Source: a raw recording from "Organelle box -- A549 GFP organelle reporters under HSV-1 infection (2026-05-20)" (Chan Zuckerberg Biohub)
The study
A collection of live A549 human lung adenocarcinoma cells, each well carrying one GFP-tagged organelle marker (eight markers in all), either uninfected or given mCherry-tagged herpes simplex virus 1 (HSV-1) at MOI 3, imaged on a spinning-disk confocal every 3 h.

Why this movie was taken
It is one of 14 fields of infected well C4 with the EEA1 marker; nine fields of well D4 are the uninfected control. Nobody chose it for what it shows, and it may be uneventful. Four panels show one field: top left, GFP-EEA1 (early endosomes), a maximum projection that may not span the cells' whole depth; top right, label-free phase; bottom left, the virus's mCherry, which fills infected cells; bottom right, Hoechst (DNA). The last three are single planes. Scale 0.349 µm per pixel; gamma 0.7 and fixed contrast for fluorescence, so the brightest parts can saturate. There are 8 frames, at 0, 3, 6, 9, 12, 15, 18 and 21 h after virus was added. The caption lists "4" for out-of-focus frames shown black; whether this is a frame number or a count is unsure. Cells can move, divide or detach unseen between frames. Bleaching, drift and focus are uncorrected.

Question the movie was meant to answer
Do the GFP-EEA1 signal, cell shape, Hoechst pattern and viral mCherry change over 21 h after virus is added, and if so when and in which cells?

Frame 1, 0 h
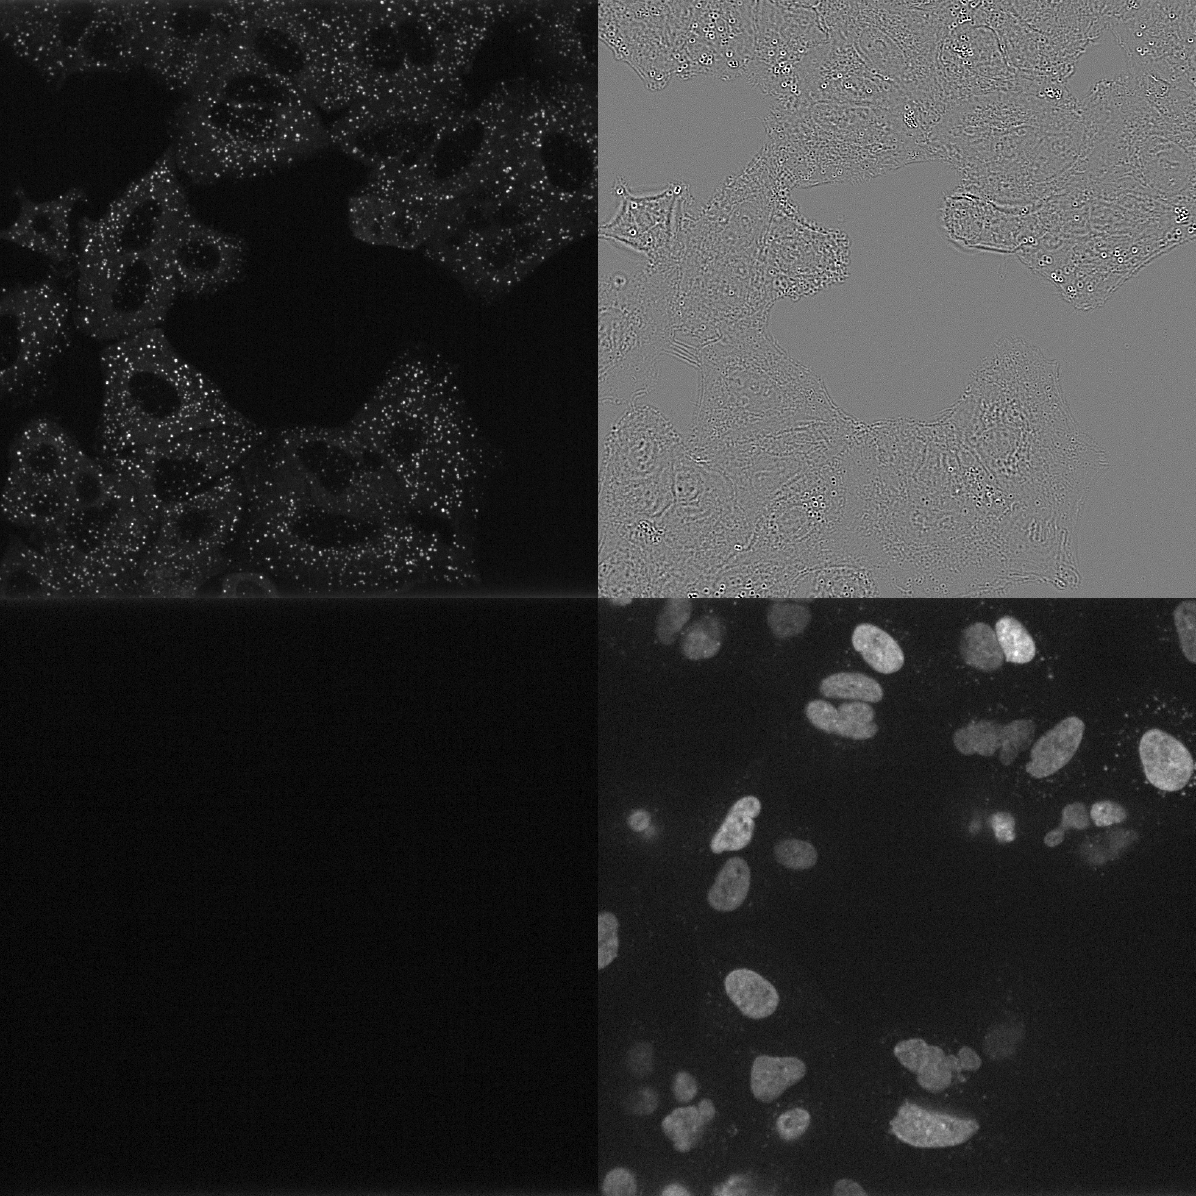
These A549 lung carcinoma cells form flat, spread islands with gaps between them, and they are still in their pre-infection state. GFP-EEA1 marks early endosomes, the first sorting stations for material taken up from the surface. EEA1 is recruited from the cytosol by Rab5 and the lipid PI3P, and it tethers endosomes so that they can fuse. Here it sits on many separate small puncta spread through the cytoplasm to the cell margins, over a faint haze that is probably unbound protein, and the nuclei are largely excluded. This fits an active endocytic system with no obvious clustering.

HSV-1 is known to enter by fusing at the plasma membrane or after endocytosis, depending on cell type. Its capsids then travel to the nucleus, where viral genes are transcribed and DNA is replicated. No cell shows mCherry above background, as expected before viral gene expression, so this frame cannot tell which cells have taken up virus.

The cells remain thin and attached in phase. Many nuclei are smooth ovals, but several are lobed or clustered with smaller bodies. These irregular nuclei are already present at time zero, so they probably reflect faulty divisions or earlier stress in this cancer line and should not later be credited to HSV-1.

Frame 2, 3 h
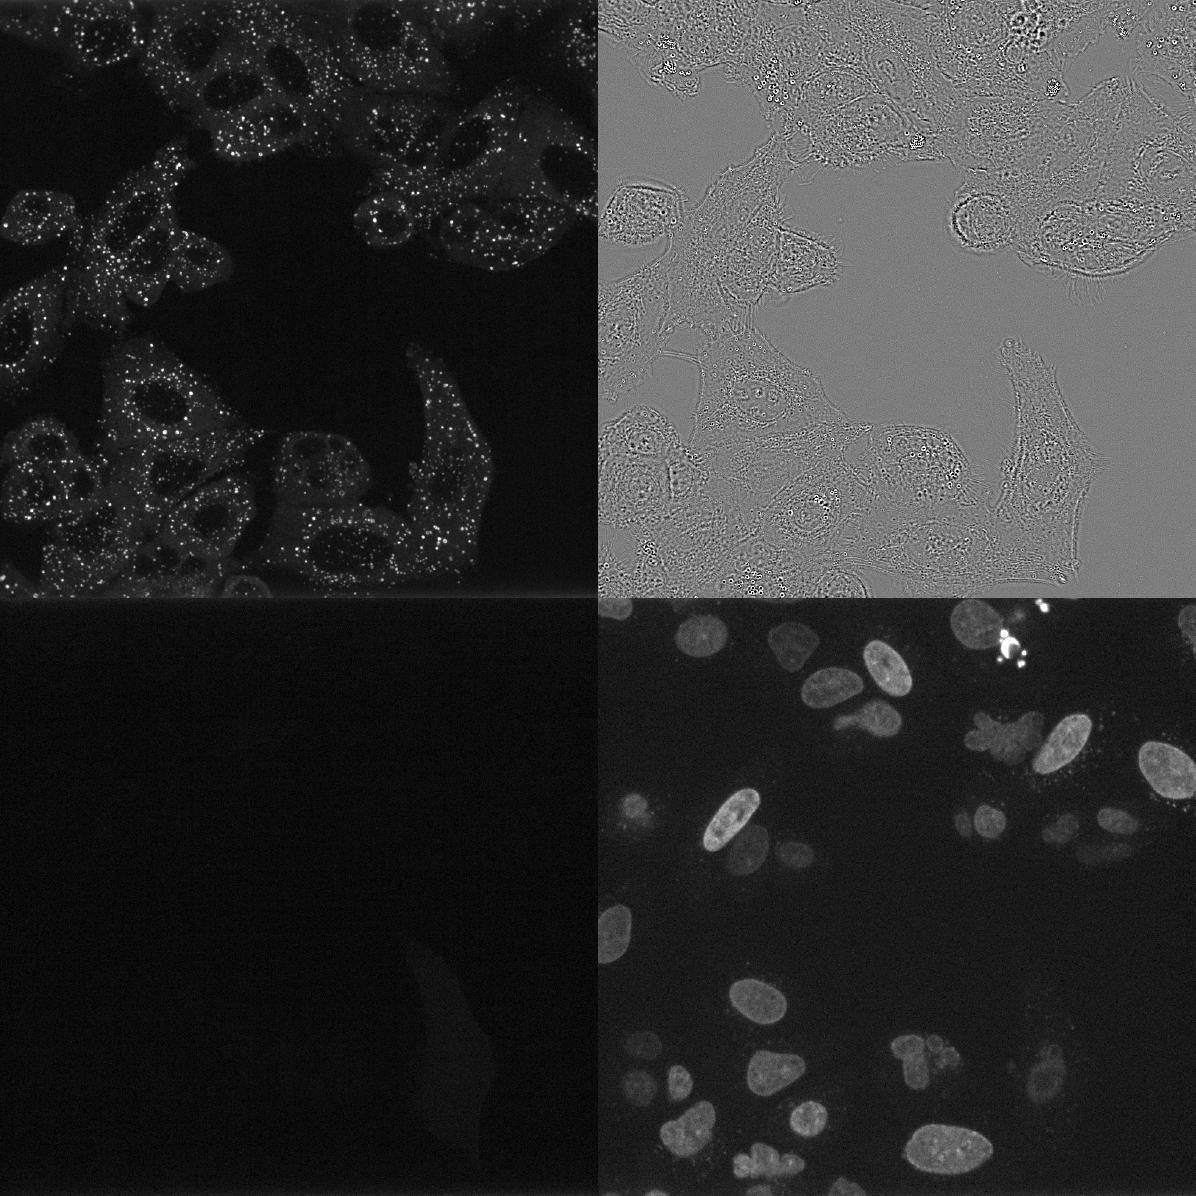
Viral gene expression has become detectable in one cell. The cell at the lower edge of the gap now carries faint mCherry throughout its body, so HSV-1 has probably delivered its genome to that nucleus and the reporter has been made and matured. The other cells remain negative, but they may hold virus whose reporter is still below detection.

Many cells have pulled in their margins, and the area they cover has fallen by about 8%. The mCherry-positive cell has narrowed into a spindle, while mCherry-negative neighbours are rounder and thicker, some with retraction fibres. Uninfected fields keep or gain cover over the same 3 h, so imaging alone does not cause this. An effect of incoming virus is probable, though something else in the inoculum remains possible.

GFP-EEA1 puncta look brighter in the contracted cells but are no more densely packed overall. Endosome fusion is possible, but overlap in thicker cells or better focus would also do this. Nuclear outlines have sharpened mainly through focus and now resemble uninfected nuclei. Very bright Hoechst fragments beside refractile bodies near the top are probably remains of a dead cell, without detectable mCherry.

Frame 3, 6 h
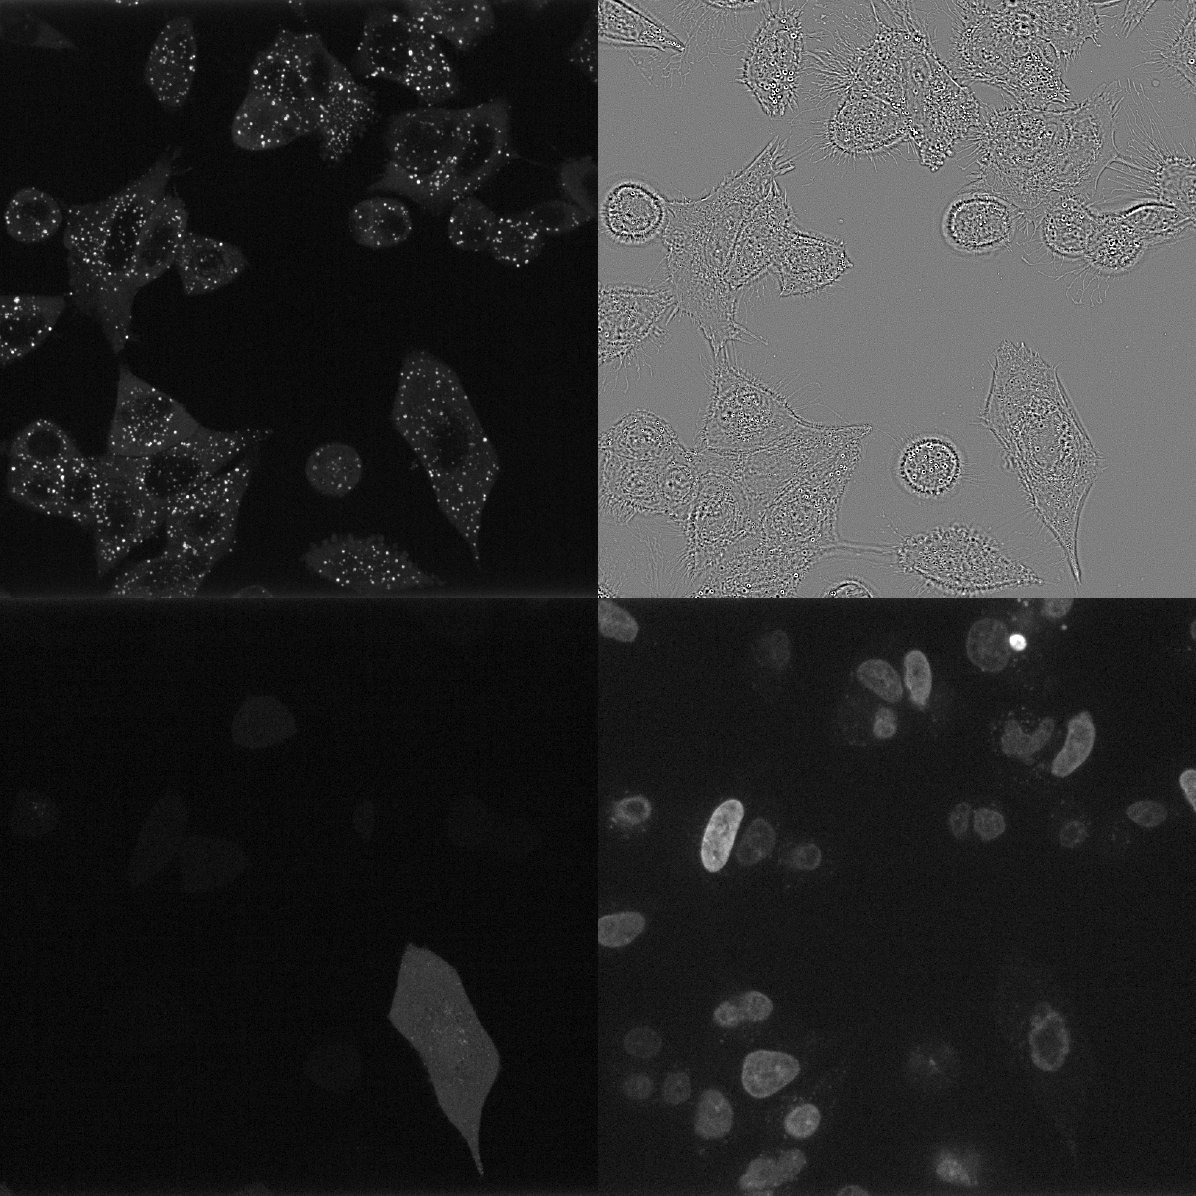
HSV-1 gene expression is now strong in the first positive cell and beginning in others. That cell's mCherry has risen about eightfold with a few brighter specks, while one cell in the upper island and several others, some rounded, are only faintly positive. Staggered onset is usual: even at MOI 5 in Vero cells, it varied by more than 3 h (PMC5671993). Differences in viral dose, entry time and events in the nucleus could contribute.

The leading cell's Hoechst signal forms an uneven rim around a dim centre, a pattern hinted at by 3 h. HSV-1 replication compartments are known to push host chromatin outward, so this is probably that process, although the single plane contributes uncertainty.

The islands are breaking apart as cells lose contact, round up and leave retraction fibres. Covered area has fallen by about 29% since 3 h, while uninfected fields lose none. The retraction therefore probably comes from infection too early for mCherry to show, or from the inoculum. Host shutoff is known to reduce integrin-adhesion and matrix proteins by 8 h (PMC7925104). Yet the brightest mCherry cell remains spread and has broadened.

GFP-EEA1 still marks separate endosomes and the leading cell keeps its number. Across the field the puncta are fewer and somewhat brighter, so fusion, or overlap in thicker cells, is possible.

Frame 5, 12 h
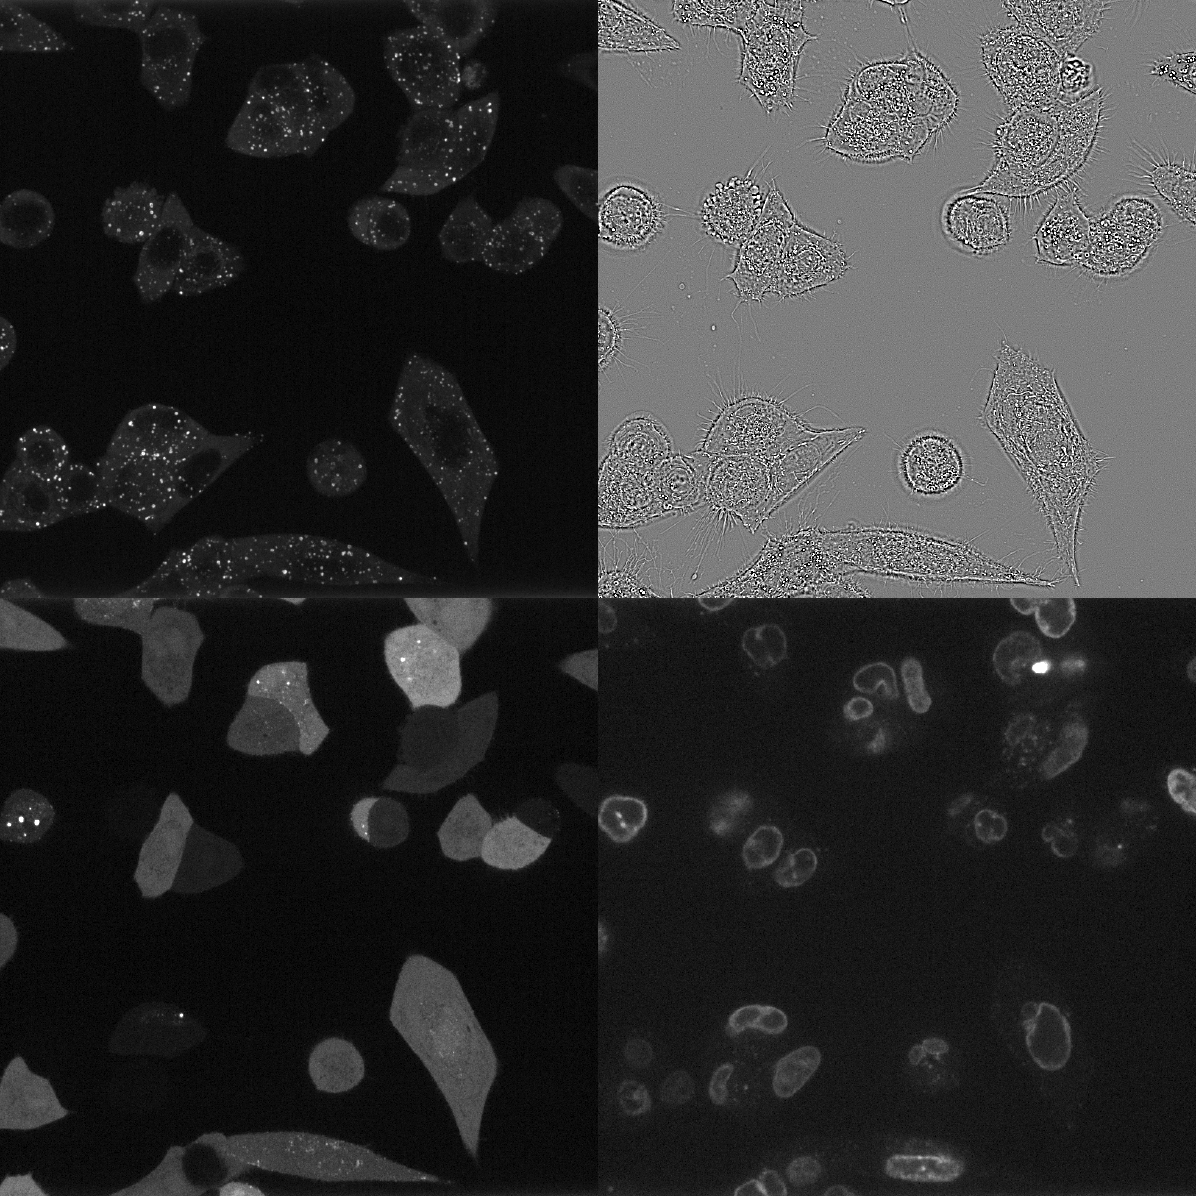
HSV-1 gene expression has spread from a few faint cells to most of the field, with reporter now in about four fifths of the cell-covered area. mCherry is strong in many cells, while the first positive cell has roughly doubled in 6 h, a slower fold rise than before. Neighbours keep very different levels across sharp borders, arguing against widespread cell fusion. Late starters may reflect slow first infections or, by now, progeny virus.

Many nuclei now show Hoechst rims around dim interiors, most clearly in the leading cell, whose nuclear section has enlarged by about a fifth. Nuclei this hollow are rare in uninfected fields, which strengthens the case for replication compartments displacing chromatin. Similar rims appear in lower-left island cells where mCherry is barely detectable, so the rim can probably precede strong reporter; a neighbouring mCherry-negative nucleus is still even.

The leading cell's EEA1 puncta are fewer and dimmer, while that island keeps bright ones. EEA1 may be leaving endosomes in that cell, but across the field puncta do not yet follow mCherry level, and a mCherry-positive spindle cell retains many. Rounding also tracks mCherry poorly: the leading cell stays spread, while a barely positive cell has rounded and blebbed.

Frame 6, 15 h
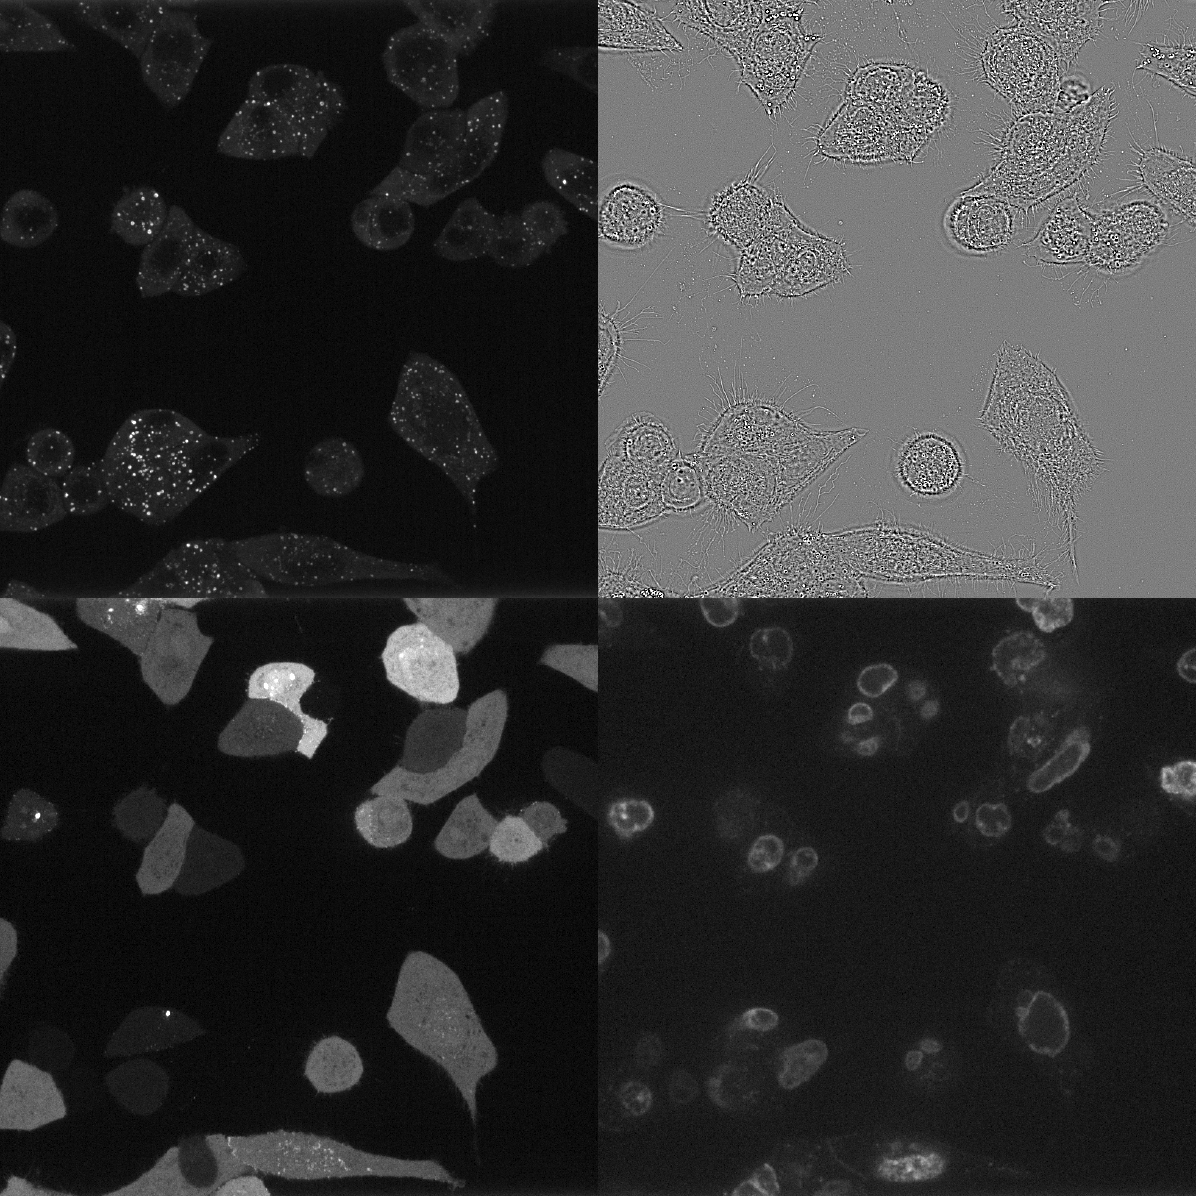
HSV-1 gene expression is still rising, but each cell keeps its own pace. mCherry has nearly tripled in one upper-island cell while its touching neighbour stays dim. A crescent-shaped cell at upper right has brightened about threefold around another dimmer one. The blebbed cell and more lower-left island cells are now faintly positive. The first positive cell has plateaued, with synthesis probably balanced by loss or bleaching. In a rounded pair the dim partner has brightened several-fold and the mCherry border has softened, but a step between them and two rimmed nuclei remain. The dimmer cell has therefore probably caught up through its own expression; free mixing after fusion should have levelled them.

The crescent cell's nucleus has changed from fairly even Hoechst to a rim around a dim interior as its mCherry rose. Hollow nuclei are now common here and nearly absent from uninfected fields, which supports replication compartments, subject to the single plane.

Some EEA1 puncta in the first positive cell are brighter than at 12 h, but their number has not recovered. Bright puncta are now scarcer in strongly mCherry-positive cells than in weak ones, and stay brightest in a barely positive lower-left cell. Reduced endosomal EEA1 late in infection is therefore likely, since uninfected fields show no such fading. The first cell's trailing end has narrowed, suggesting modest retraction.

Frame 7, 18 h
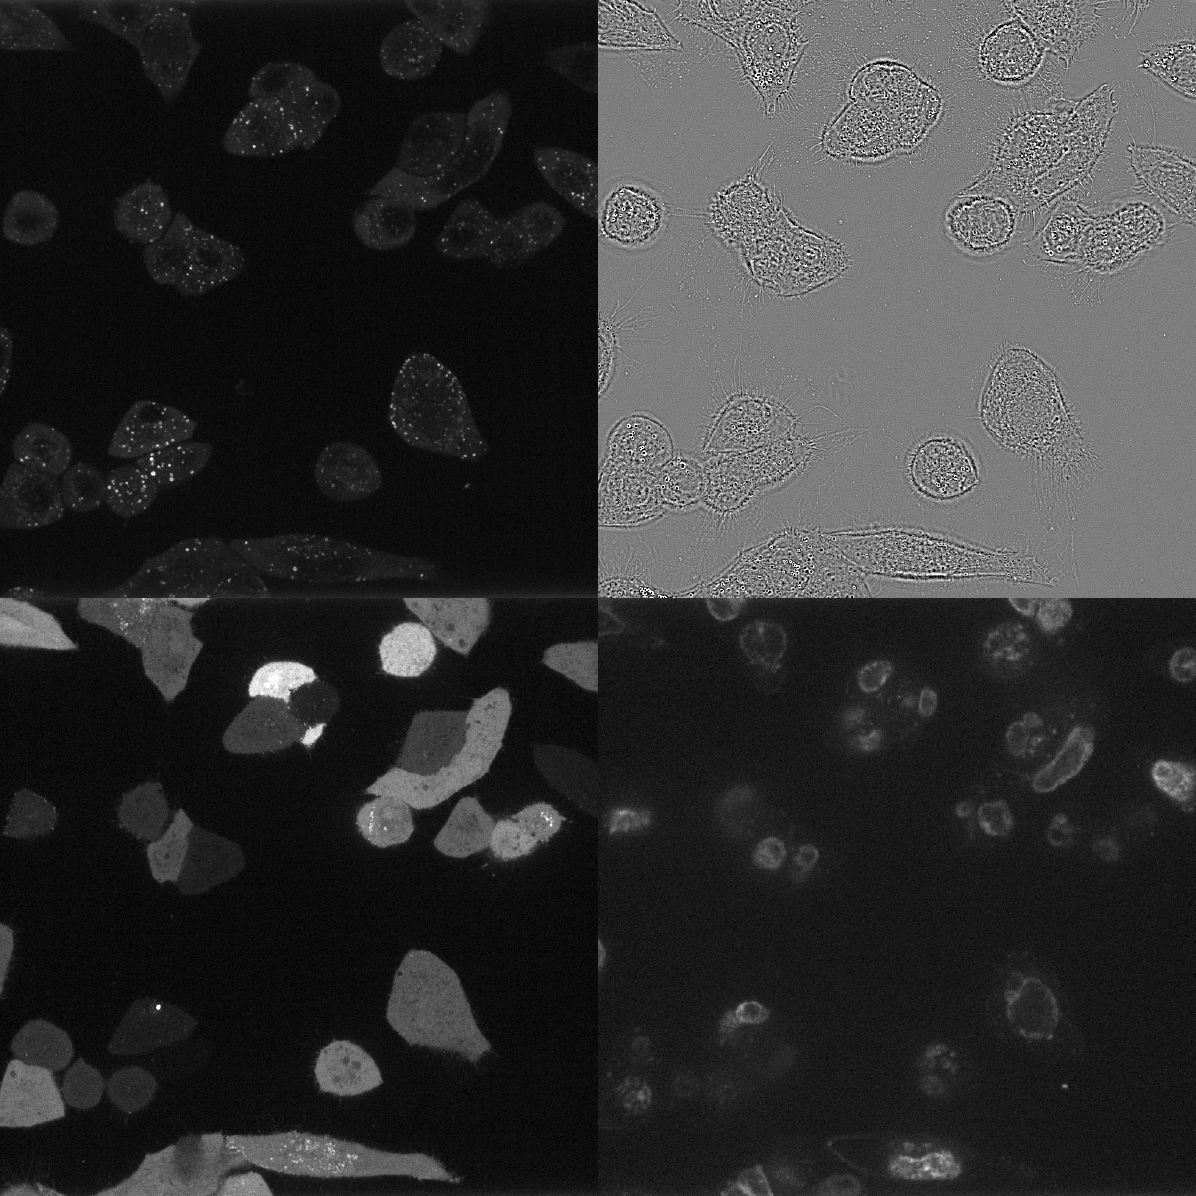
Some infected cells are now losing their hold on the substrate while others are still gaining viral reporter. The first positive cell has pulled in its trailing end, losing about a fifth of its footprint and leaving retraction fibres behind, while its mCherry stays on a plateau. The bright upper-right cell has contracted from spread to nearly spherical, halving its outline. This is probably late HSV-1 cytopathic rounding, from weakened adhesions and remodelled actin. mCherry remains inside these cells, so their membranes have not grossly failed. The crescent cell's mCherry has meanwhile risen by about 60%.

The lower-left island has contracted too, and several members are now faintly or more clearly mCherry-positive. Round mCherry-free spaces have appeared in the lower central rounded cell and in cells at upper right; these may be vacuoles, though in the central cell they lie near patchy Hoechst and could be nuclear.

EEA1 puncta have weakened in many cells, most where mCherry is strongest: bright puncta are several times denser in weakly positive cells. This gradient within one frame, and stable puncta in uninfected fields, argue against bleaching alone. One nearly mCherry-negative island cell keeps large, bright puncta, whereas the first positive cell still has many small ones, so viral expression does not simply abolish early endosomes.

